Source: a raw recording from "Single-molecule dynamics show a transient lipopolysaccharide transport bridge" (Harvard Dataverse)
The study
The authors label single subunits (LptA, B, C, D or E) of the machine that carries LPS from the inner to the outer membrane and film them in bacteria, inferred to be live Escherichia coli. Some strains carry arabinose-inducible LptC variants or an LptC-LptA fusion; others undergo LpxC inhibition; each has controls.

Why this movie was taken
It is one of several recordings of labelled LptB, the inner-membrane complex's cytoplasmic ATPase, with the LptC-LptA fusion induced by arabinose (concentration unknown); uninduced controls were also filmed. Yellow to white: LptB (dye unknown; subunit inferred from strain number). Blue: cell bodies from one inverted phase-contrast still taken about 19 s earlier and repeated in every frame, so it cannot show change and may be offset. TIRF lights only the cell side next to the coverslip. 150 frames, 0.10 s apart, 0 to 15.2 s, the start of a 41 s recording; 30.7 µm square crop, 0.080 µm per pixel. Smoothed, static background subtracted, fixed contrast (brightest objects saturate), no bleach or drift correction. No stimulus during the movie. Spots can also vanish by bleaching, blinking or leaving the lit zone; some may be dye on the glass. Brightness and spot counts are not comparable between movies.

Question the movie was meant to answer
How do individual LptB spots behave, in position, movement and persistence, when the LptC-LptA fusion is induced?

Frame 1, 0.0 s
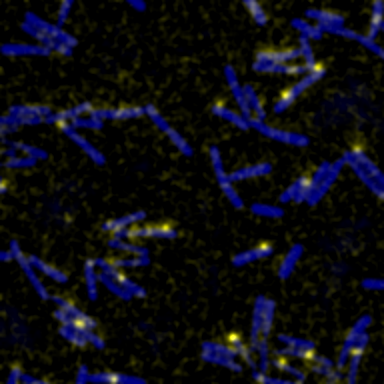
These rod-shaped bacteria, inferred to be E. coli, build LPS at the inner membrane and must move it across the periplasm to the cell surface. Known work shows that an LptB dimer in the cytoplasm hydrolyses ATP to drive LptF and LptG, which lift LPS out of the inner membrane and pass it to LptC. LptA then bridges the periplasm to LptD and LptE in the outer membrane. A labelled LptB in an unbridged complex should diffuse with the inner membrane, whereas a complete bridge would probably tether it to the slow-moving outer-membrane proteins. The induced LptC-LptA fusion tests how joining two bridge parts affects that behaviour, although its effect cannot be judged without the control.

At the start, detectable LptB is sparse and uneven between cells: some carry one or two compact spots, many show none, and a few have fainter signal spread along the body. Compact spots fit LptB that stayed nearly still during the exposure, while spread signal could be moving LptB or several overlapping molecules. Spots occur near poles and along flanks, but many sit to the same side of their cells, suggesting an offset from the earlier still, so exact placement is uncertain. One frame cannot show mobility or persistence.

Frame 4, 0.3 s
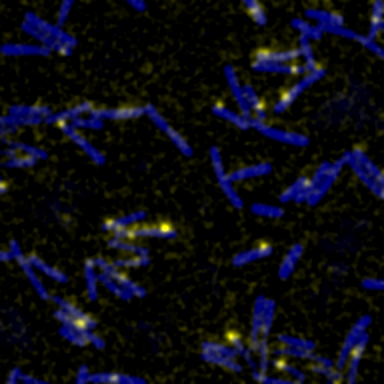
Several LptB molecules hold their positions over 0.3 s, the first sign in this movie of a slow population. Spots near the poles of three separate cells shift by roughly 0.1 µm or less, within the localisation uncertainty here. A membrane complex diffusing freely at about 0.1 µm²/s, a plausible value for a large inner-membrane protein, would typically move about 0.3 µm. These LptB are therefore probably held back, perhaps by a bridge to the outer membrane, but the interval is short and dye stuck to the glass would look the same.

Other LptB signal is less steady. In one cell of the upper cluster, signal spread along the body gathers toward one end, as mobile or overlapping molecules might. A polar spot on a nearby cell dims after 0.1 s, and one in the lower cluster is lost between 0.2 and 0.3 s, while a flank spot strengthens on a short cell. None shows a traceable path, so bleaching, blinking or leaving the lit zone explains these changes as well as unbinding does.

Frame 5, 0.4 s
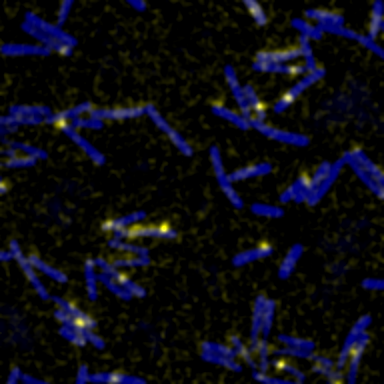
One LptB spot beside a cell in the lower cluster, bright at 0.3 s, is gone by 0.4 s, with no comparable spot appearing nearby. Such an abrupt loss fits one dye, or very few, switching off. LptB works as a dimer, but a single visible dye could report it if labelling is incomplete. Fast release into the cytoplasm would look the same, so this loss does not measure how long a bridge lasts.

The slow population persists: the brightest spot in the middle cluster and the polar spot on the isolated short cell barely move. Within the same middle-cluster cell, however, a compact patch of LptB spreads along the flank while the bright spot near the other end stays put. Held and mobile LptB may therefore share one cell, though overlapping molecules could also explain the spread. In the upper cluster, the LptB signal that had gathered at one cell end fades back to a fainter band, so that gathering was brief and does not indicate stable capture.

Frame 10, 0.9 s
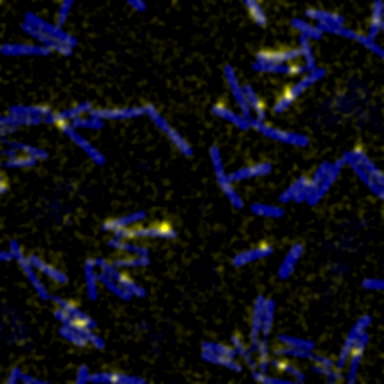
The slow LptB population has now held for 0.9 s. The brightest spot in the middle cluster, the polar spot on the isolated short cell and others have moved no more than about 0.1 µm, whereas free diffusion at the rate assumed earlier would typically carry them about 0.6 µm. This strengthens the case for tethering, probably through a bridge, although dye on the glass remains possible.

LptB at one pole in the upper-right group dims at 0.6 s and returns at the same pole by 0.7 s. Blinking of a held molecule explains this better than unbinding, so a brief loss need not mean a broken bridge.

Other LptB is less confined. In the middle-cluster cell, the flank patch fades by 0.5 s while its bright neighbour stays. On another upper-right cell, the signal spreads and its centre shifts about 0.2 µm along the cell by 0.9 s, through movement or a second, overlapping molecule. The upper cluster's band also brightens toward one end again, so that signal still fluctuates.

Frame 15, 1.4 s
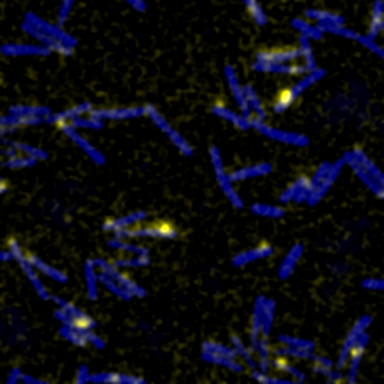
LptB on the upper-right cell is moving as well as brightening. Its spot is farthest from the nearer pole at 1.0 s, then slides back toward that pole by about 0.4 µm by 1.4 s, saturating and elongating as it goes. The slide through intermediate positions fits a mobile complex, while the extra brightness and length suggest a second labelled LptB arriving or switching on beside it. This does not show that the complexes assemble together; they may simply be too close to resolve.

On two adjoining cells left of the middle cluster, LptB becomes visible near the ends, one by 1.1 s and the other clearest at 1.2 s. Neither has a visible approach path, so capture and dye recovery are both possible. The upper-right neighbour's spot fades sharply after 0.9 s, probably by bleaching, blinking or release.

The slow population persists: the middle cluster's brightest LptB dims at 1.2 s yet recovers at the same place, as a blinking tethered molecule would, and the isolated short cell's polar spot still holds.

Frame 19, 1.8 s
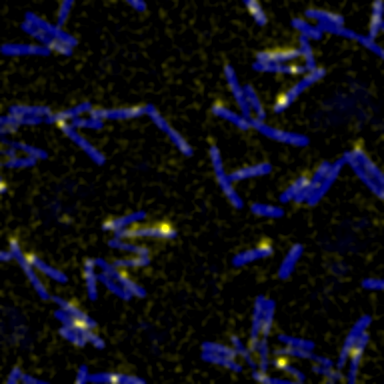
LptB on the upper-right cell keeps sliding toward the nearer pole and then slows. Its centre passes through intermediate positions in successive frames, moving a further 0.4 µm from 1.4 to 1.8 s, about what the assumed free diffusion would give. This complex was therefore probably not bridged during the slide. Losing one of two unresolved molecules could also shift the centre toward the survivor, but would more easily produce a jump. The excess light fades from 1.5 s and is weakest at 1.6 s before the spot becomes compact, so a second molecule may also have bleached, blinked, been released or moved off.

The slow population still holds at 1.8 s: LptB in the middle cluster and on the isolated short cell stays within about 0.1 µm, against roughly 0.8 µm expected from the assumed free diffusion. On a flank below the middle cluster, and near one end of a cell to its left, LptB spots strengthen in place with no visible approach, so dye recovery is as likely as capture.

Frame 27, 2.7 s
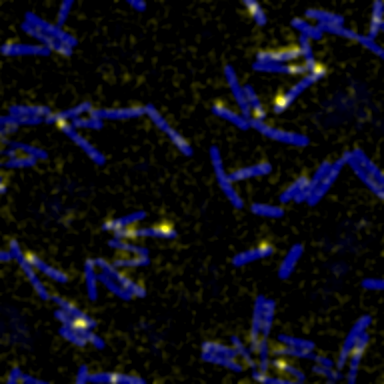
A slow LptB returns on the upper-right cell, at or near the pole opposite the spot that slid. That pole was lit at the start and had been dark since about 0.7 s; it is barely detectable at 2.1 s, clear at 2.2 s, and brightens to 2.7 s within about 0.2 µm of the original place. The sliding spot stays lit almost 4 µm away, so one molecule has not crossed the cell. A held dye recovering from a long dark period fits well; capture of another LptB is possible, and a neighbouring cell ending there could own the spot. Another LptB emerges near a cell end in the adjacent group by 2.7 s, again with no visible approach.

Losses are equally local. A polar LptB left of the middle cluster persists to 2.3 s, then fades by 2.6 s while its neighbour remains. One at a cell end beside the dense right-hand group, lit since the start, goes dark by 2.7 s. A lower-cluster spot dims at 2.1 s, returns at 2.2 s and weakens again without moving, as a blinking held molecule would.

The middle cluster's flank LptB gathers at 2.3 s and weakens by 2.6 s, while the held LptB remains within about 0.1 µm, against roughly 1 µm expected by 2.7 s from the assumed free diffusion.

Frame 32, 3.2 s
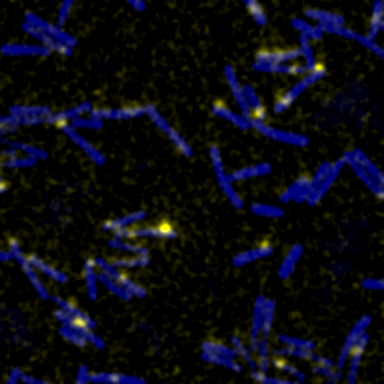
The upper-right cell loses most of the light from its first LptB between 3.1 and 3.3 s, after that spot had stayed near one pole since 1.7 s. So abrupt a drop fits one dye switching off or a fast release. The weaker, elongated signal left behind at 3.2 s could be mobile LptB or another molecule. The LptB at or near the opposite pole stays lit, so this loss is local.

Below the middle cluster, LptB comes back on the flank where it was bright in the first second and weakest at about 2.3 s; it is clear by 2.8 s and stays to 3.2 s. Recovery so near the old place favours a held molecule whose dye dimmed over a new arrival. To the left, a spot near one cell end weakens from about 3.0 s as the neighbouring cell's pole brightens; these are probably separate molecules, not a transfer. In the upper-right group, LptB near a cell end dims from 2.9 s and recovers in place by 3.2 s, favouring blinking over unbinding.

The middle cluster's slow LptB still holds within about 0.1 µm, even as its flank signal spreads at 2.8 s.

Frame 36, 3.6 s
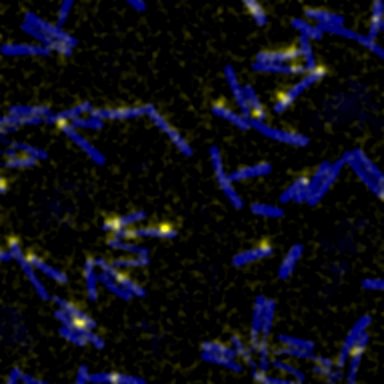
LptB returns near the pole of the upper-right cell where light was lost at 3.2 s. The residual signal is weakest and spread at 3.3 s, then compact and bright by 3.5 s. The loss therefore need not have been permanent bleaching; a held molecule blinking or going briefly out of view fits, but so does capture of another LptB. LptB at or near the opposite pole dims by 3.6 s without a detectable transfer.

Left of the middle cluster, a polar LptB vanishes at 3.3 s and is back in place by 3.5 s, alongside its neighbour's spot. Their coexistence supports two molecules, one probably blinking. A lower-cluster LptB is bright at 3.3 s but lost by 3.4 s and stays dark, so bleaching or release remain possible.

In the middle cluster, flank LptB spreads toward the held spot at 3.3 s, gathers away from it at 3.4 s, then fades, as mobile or overlapping molecules might. The held LptB stays within about 0.1 µm.

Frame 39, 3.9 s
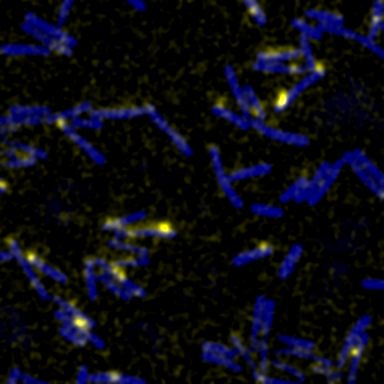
LptB signal builds again near the first pole of the upper-right cell, brightening from 3.8 s and becoming saturated and elongated at 3.9 s. A second labelled LptB arriving or switching on beside the first fits best. The similar build-up at 1.4 s lay about 0.4 µm farther from the pole, so one fixed site that repeatedly catches LptB does not explain both; molecules moving along the same stretch of membrane may overlap by chance, or one dye may blink near another. The opposite pole's LptB stays lit, so it was not the source.

In the middle cluster, flank LptB spreads into a continuous band reaching the held spot at 3.8 and 3.9 s, while that spot stays within about 0.1 µm. This again fits mobile LptB passing a tethered molecule, or overlapping molecules. On the flank below, a compact LptB spot lengthens and its centre shifts roughly 0.4 µm only at 3.9 s, by movement or a second molecule.

Left of the middle cluster, the polar LptB that returned at 3.5 s fades again by 3.7 s and recovers only weakly, while its neighbour holds, supporting separate molecules.

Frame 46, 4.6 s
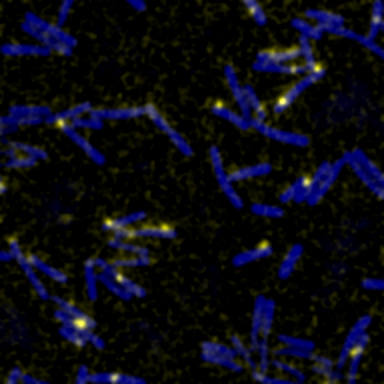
The upper-right cell sheds its extra LptB signal again but keeps an LptB near the same pole. The signal there is saturated at 4.0 s, dims and spreads at 4.1 s, saturates again at 4.3 s, then weakens to one compact spot by 4.6 s, about 0.1 µm from the 3.9 s centre. This flicker favours a dye blinking beside a persistent LptB over repeated fresh captures at a special site.

The middle cluster's slow LptB stays bright and in place to 4.5 s, then loses at least a third of its light at 4.6 s while remaining a distinct spot. It recovered from a similar dimming at 1.2 s, so one frame cannot show that a bridge broke.

LptB returns in the dense group to the right, faint at 4.3 s and distinct by 4.6 s, within about 0.1 µm of a spot that was bright at the start and had faded by about 3.3 s. A held dye recovering fits this better than a new arrival. A lower-left polar LptB fades over the same period, by bleaching, blinking or release. Below the middle cluster, the elongated flank signal becomes compact again by 4.3 s, favouring a second transient molecule there over lasting movement.

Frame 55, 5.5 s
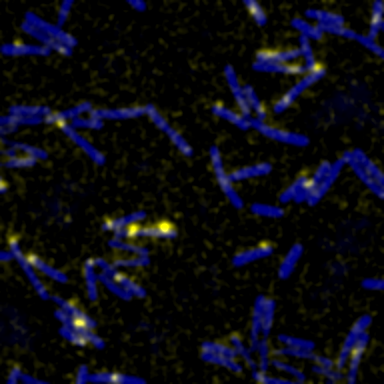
The middle cluster's slow LptB recovers where it dimmed: it brightens by 4.7 s, saturates by 4.9 s and stays within about 0.1 µm to 5.5 s. The 4.6 s dimming was therefore probably a blink rather than a broken bridge. By 5.5 s its spot is broader and brighter, as if a second labelled LptB had arrived or switched on beside it.

On the same cell, flank LptB extends as a band at 4.9 to 5.1 s, becomes compact at 5.3 s and is bright by 5.5 s, about 2.6 µm from the held spot. A mobile LptB slowing down there would look like this, and so would dye recovery. Because both spots are lit together, neither replaced the other.

The upper-right cell's LptB near its first pole stays bright to 5.3 s, then loses most of its light by 5.5 s while the opposite pole stays lit. Light near this pole has recovered before, so bleaching, blinking and release all remain possible. The isolated short cell's LptB holds its position, its brightness varying only within its usual range.

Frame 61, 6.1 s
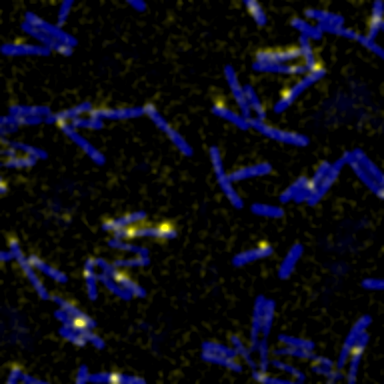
LptB on the middle cluster's flank now behaves more like a slow molecule. The signal that was a spread band at 4.9 to 5.1 s remains a compact spot from 5.5 to 6.1 s, drifting no more than about 0.2 µm, whereas the assumed free diffusion would give roughly 0.5 µm. A mobile complex completing a bridge could do this, but a different, already held LptB whose dye switched on would look the same. A band still joins the two spots at 5.6 s, so some LptB may remain mobile. The original held spot stays in place and loses its extra breadth after 5.5 s, as if an added molecule went dark or left.

The upper-right cell's LptB is visible again by 5.6 s and saturates at 5.8 s, but not at its former place: its centre moves steadily away from the first pole, about 0.4 µm between 5.3 and 6.1 s. A mobile complex sliding along the membrane fits this better than one held dye blinking, although a different molecule could have lit up nearby. The isolated short cell's LptB stays put. In the upper cluster, LptB signal evens out into a band along the cell, as mobile or overlapping molecules might.

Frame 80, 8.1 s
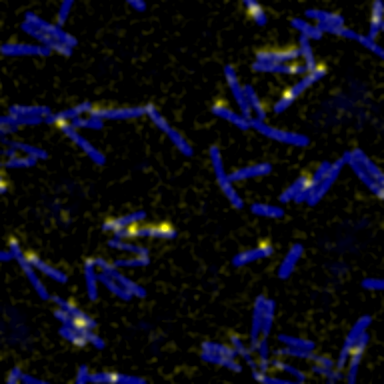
LptB on the middle cluster's flank now looks held rather than merely pausing. Since 5.5 s its spot has stayed within about 0.2 µm, where the assumed free diffusion would give roughly 1 µm. It weakens into a band at 7.8 s but is compact again near the same place at 8.1 s, as a blinking tethered molecule beside mobile LptB would be. The cell's original slow LptB and the isolated short cell's polar LptB also hold position, consistent with bridging, though dye stuck to the glass is not excluded.

Below the middle cluster, the flank LptB stays in place to 7.1 s, then is gone by 7.4 s and remains dark to 8.1 s. This is a longer loss than the earlier blinks, so bleaching or release becomes more likely. To the left, LptB strengthens at a cell pole from 7.1 s and persists without a visible approach.

On the upper-right cell, the LptB that slid away from the first pole now pauses: from 6.2 to 8.1 s it stays within about 0.15 µm of one place, dimming near 6.6 s and recovering by 7.0 s. Temporary tethering would arrest a mobile complex like this, but so would a local obstacle or a different, already held molecule. The opposite pole's signal dims and recovers by 7.8 s, favouring blinking.

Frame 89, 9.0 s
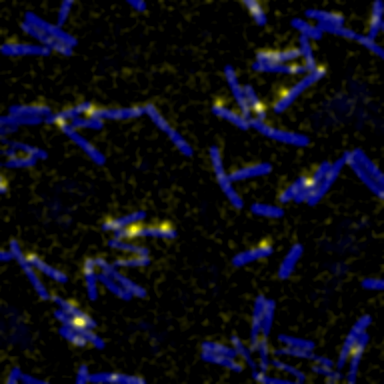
An LptB on a short cell in the upper-right group switches from barely detectable to bright between 8.1 and 8.2 s, then stays within roughly 0.1 µm to 9.0 s, where the assumed free diffusion would give nearly 0.6 µm. It thus joins the slow population at once. A diffusing complex completing a bridge could do this, but faint signal was already close by at 8.1 s, so a held LptB whose dye recovered fits equally well. Another LptB emerges near a cell junction in the upper-left group, from 8.8 s and clear by 9.0 s, again without a visible approach.

On the upper-right cell, the LptB that paused earlier moves only about 0.2 µm over 0.9 s, mostly across the cell, and dims at the end. That is slower than the assumed diffusion; loose tethering or unequal fading of two unresolved molecules could explain it. Lower left, a polar LptB is lost between 8.7 and 8.8 s and stays dark to 9.0 s, while its neighbour persists, so this loss too is local.

The middle cluster's two LptB spots fluctuate independently in brightness but keep their places, still favouring two separately held molecules.

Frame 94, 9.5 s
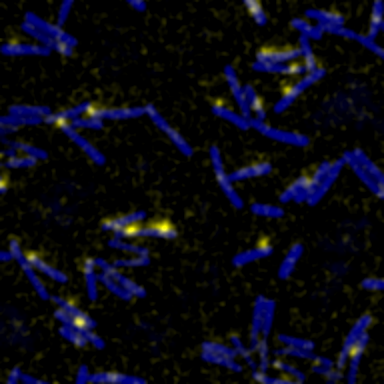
An LptB on a short cell in the upper-right group, probably the one that lit up at 8.2 s, loses most of its light between 9.1 and 9.2 s. It leaves a weak, elongated signal nearby to 9.5 s. A visible period of only about 1 s with abrupt edges fits one dye switching on and off; brief tethering followed by release would look similar, so this is not a measure of bridge lifetime.

On the upper-right cell, LptB at or near the far pole fades by 9.1 s, flickers weakly and is almost gone by 9.5 s. The other spot shifts about 0.3 µm along the cell, away from the first pole, between 9.1 and 9.2 s, then stays there to 9.5 s. This is a new direction, not a continuation of its small sideways shift; a mobile complex between pauses would move like this, as would light passing from one unresolved molecule to another.

In the middle cluster, a band of LptB joins the two slow spots from 9.3 s and the spot nearer the cell end broadens by 9.5 s. Mobile LptB between tethered complexes, or extra overlapping molecules, could explain this. The isolated short cell's LptB and the newly lit upper-left LptB hold their places.

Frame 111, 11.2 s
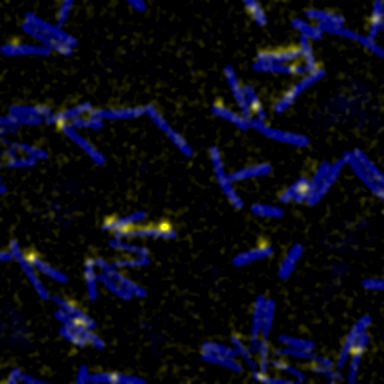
One of the middle cluster's two slow LptB spots, the one farther from the cell end, stays near its place to 10.9 s, then dims by 11.2 s as its centre shifts about 0.3 µm away from its bright neighbour; a faint band still joins them. The neighbour does not move, so this change is local. One held LptB going dark beside a second molecule would look like this, and so would a complex starting to move.

The lower-left bright LptB also dims in place, losing about two fifths of its light by 11.2 s. A partial loss fits one of several labelled LptB in the spot switching off.

On the upper-right cell, the LptB that shifted at 9.2 s moves only about 0.2 µm to 10.9 s, then loses about half its light by 11.2 s. This second pause supports intermittent holding, though unequal fading of unresolved molecules remains possible. Weak signal returns at the far pole by 10.9 s while this spot is still lit, which argues against transfer.

The nearby short cell's LptB brightens again by 10.6 s close to its former place, favouring blinking over release at 9.2 s. The upper-left junction's LptB fades by 10.3 s. The isolated short cell's LptB still holds, as a tethered complex or dye on the glass would.

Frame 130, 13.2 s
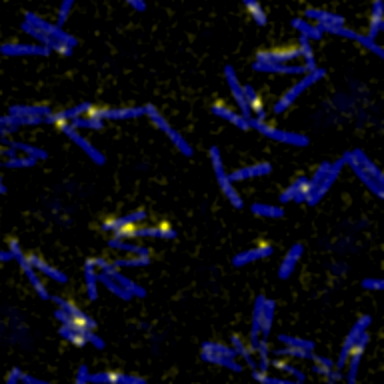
LptB on the upper-right cell moves again before it vanishes. From 11.3 to 12.3 s its dim spot slides about 0.7 µm back toward the first pole, close to what the assumed free diffusion would give, then goes dark after about 12.4 s. A complex leaving its pause, perhaps unbridged, would do this; bleaching could then end the track.

On the middle cluster's flank, LptB is still shifted at 11.8 s, when the faint band sharpens into a spot. It stays weak until 12.5 s and saturates by 12.9 s, within about 0.3 µm of its place before 11.2 s. A slow return of one complex fits, and so do two unresolved LptB trading brightness. The band between the two slow spots thins as the flank spot brightens, as capture of mobile LptB might do, but its fluctuations make that only a guess.

In the upper-left group, LptB returns at the cell junction that was lit from 8.8 to about 10 s, distinct by 12.5 s and then held to 13.2 s, so recovery of a held dye is likely. The lower-left bright LptB regains its light at 11.5 s in one step, as a blink would.

In the upper cluster, a steady LptB lit since the start disappears in one step at 12.5 s, probably one dye bleaching. A polar LptB left of the middle cluster fades gradually from 11.3 s. The isolated short cell's LptB still holds.

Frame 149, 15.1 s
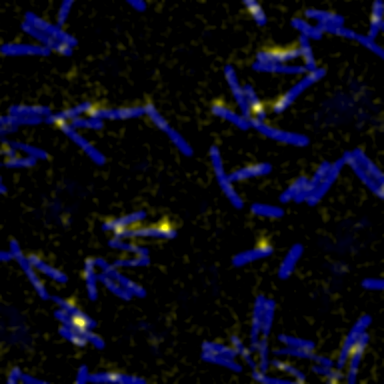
LptB on the middle cluster's flank loses the saturated signal by 13.5 s, leaving a weaker spot about 0.7 µm farther along the cell. That spot stays there to 14.1 s, fades into a band by 14.8 s and is compact again at 15.1 s. The brighter signal was already elongated toward it, so two unresolved LptB molecules, one lost, explain this better than one jumping. The band toward the held spot strengthens as the bright signal falls, as release into a mobile pool might do, though bleaching beside other molecules fits too.

In the dense group to the right, LptB holds from 13.2 to 14.1 s and is largely lost by 14.5 s, through bleaching, blinking or release. LptB appears at one end of an upper-right cell by 15.1 s, probably the cell that had gone dark, so that darkness was not final.

The middle cluster's bright LptB and the isolated short cell's spot still hold after 15 s. Long-lived bridges could explain this, but without the uninduced control it cannot be credited to the fusion.

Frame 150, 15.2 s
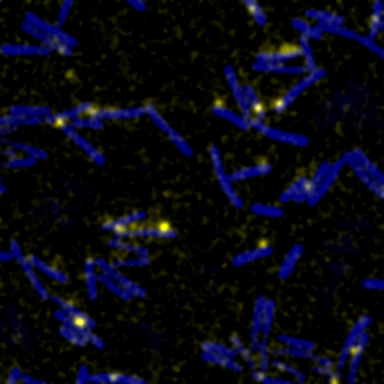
The two LptB populations persist to the end of this clip, although one 0.1 s step adds little. The bright LptB in the middle cluster and lower left and the isolated short cell's polar spot stay within about 0.1 µm, as tethered complexes or dye on the glass would. At the assumed free diffusion, a molecule would typically move only about 0.2 µm in this step, so the case for tethering rests on the preceding 15 s.

Less confined LptB still fluctuates. In the upper cluster, the band's peak shifts about 0.7 µm toward one cell end, farther than that rate predicts, so unequal light from overlapping molecules is likelier than one molecule moving. The upper-right cell's returning LptB becomes compact at its pole, as slowing or a recovering dye would produce. Weak LptB reappears in the dense group to the right, so dye recovery or another molecule's arrival remains possible there.

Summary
*E. coli* moves LPS to its surface through the Lpt machine: LptB's ATPase activity drives LptFG to extract LPS, which passes to LptC and then along the LptA bridge to LptDE in the outer membrane. An unbridged complex should diffuse. A bridged one should barely move, because outer-membrane proteins and LPS are immobile over minutes [PMC11912417], and linking the inner-membrane protein TolA to an outer-membrane protein strongly restricts it [PMC5852019].

Slow LptB persisted throughout. Spots in the middle cluster, lower left and on the isolated short cell shared a stage drift of about 0.1 µm; without it they ended within about 0.03 µm of where they started. One LptB on the upper-right cell behaved differently: it slid toward the first pole from 1.0 to 2.1 s, moved away from 5.3 to 6.2 s, paused, stepped on at 9.2 s, and slid back from 11.3 s before going dark after 12.4 s. The middle cluster's second LptB alternated between band and compact spot, was compact mostly from 5.5 to 10.9 s, shifted and dimmed at 11.2 s, saturated nearby at 12.9 s and faded by 13.5 s. Other spots vanished abruptly, including two in the lower cluster by 0.4 s, the flank LptB below the middle cluster by 7.4 s and one in the upper cluster at 12.5 s. Most appeared or vanished without a visible path, so bleaching or blinking often explains them as well as binding or release does.

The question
The movie answers partly. During induction, many LptB spots are effectively stationary: the isolated short cell's spot and the middle cluster's held spot scatter by only about 0.03 µm in each direction, no more after 10 s than after 0.1 s. The persistent spots checked all lie on cell bodies once the outline offset of about 0.3 µm is allowed for, so dye on bare glass is unlikely to explain most of them. The upper-right LptB wanders over about 1 µm of membrane in 12 s, at roughly 0.03 µm²/s if it is one complex, with pauses. Bands, as in the upper cluster, change from frame to frame, but overlap prevents clear tracks. Visible persistence ranges from under 1 s to over 15 s and does not measure bridge lifetime. Two uninduced recordings also contain many stationary spots lasting over 10 s, about as many as in the induced ones, so slow LptB is not unique to the fusion. Strain labels and brightness differ, so these few clips cannot show whether the fusion changes the slow fraction.

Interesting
1. LptB repeatedly lights the same places. The upper-right cell's far pole is lit at 0.0, dark at 1.8 and lit again at 4.6 s; the upper-left junction is lit at 9.5, dark at 11.6 and lit again at 13.2 s. The dense group's site behaves similarly. Blinking is likeliest; recurrent capture at LptDE-rich sites is possible. Confidence in recurrence is high, in cause low. Test: fixed-cell blinking controls and two-colour LptD imaging.

2. One LptB seems to switch between sliding and pausing (1.0 to 12.4 s, upper-right cell), perhaps a complex that bridges only for seconds. Two unresolved molecules fading unequally could mimic part of this. Confidence: moderate for the movement, low for bridging. Test: sparser labelling, faster tracking and a bridge-defective LptC.

3. Several persistent spots lie near cell ends. In other work old OmpF accumulates at poles, but LptD islands were distributed randomly [PMC11912417], so bridges need not prefer poles. Confidence: low, because the outlines are offset and TIRF sees one side. Test: simultaneous membrane imaging with pole-age tracking.

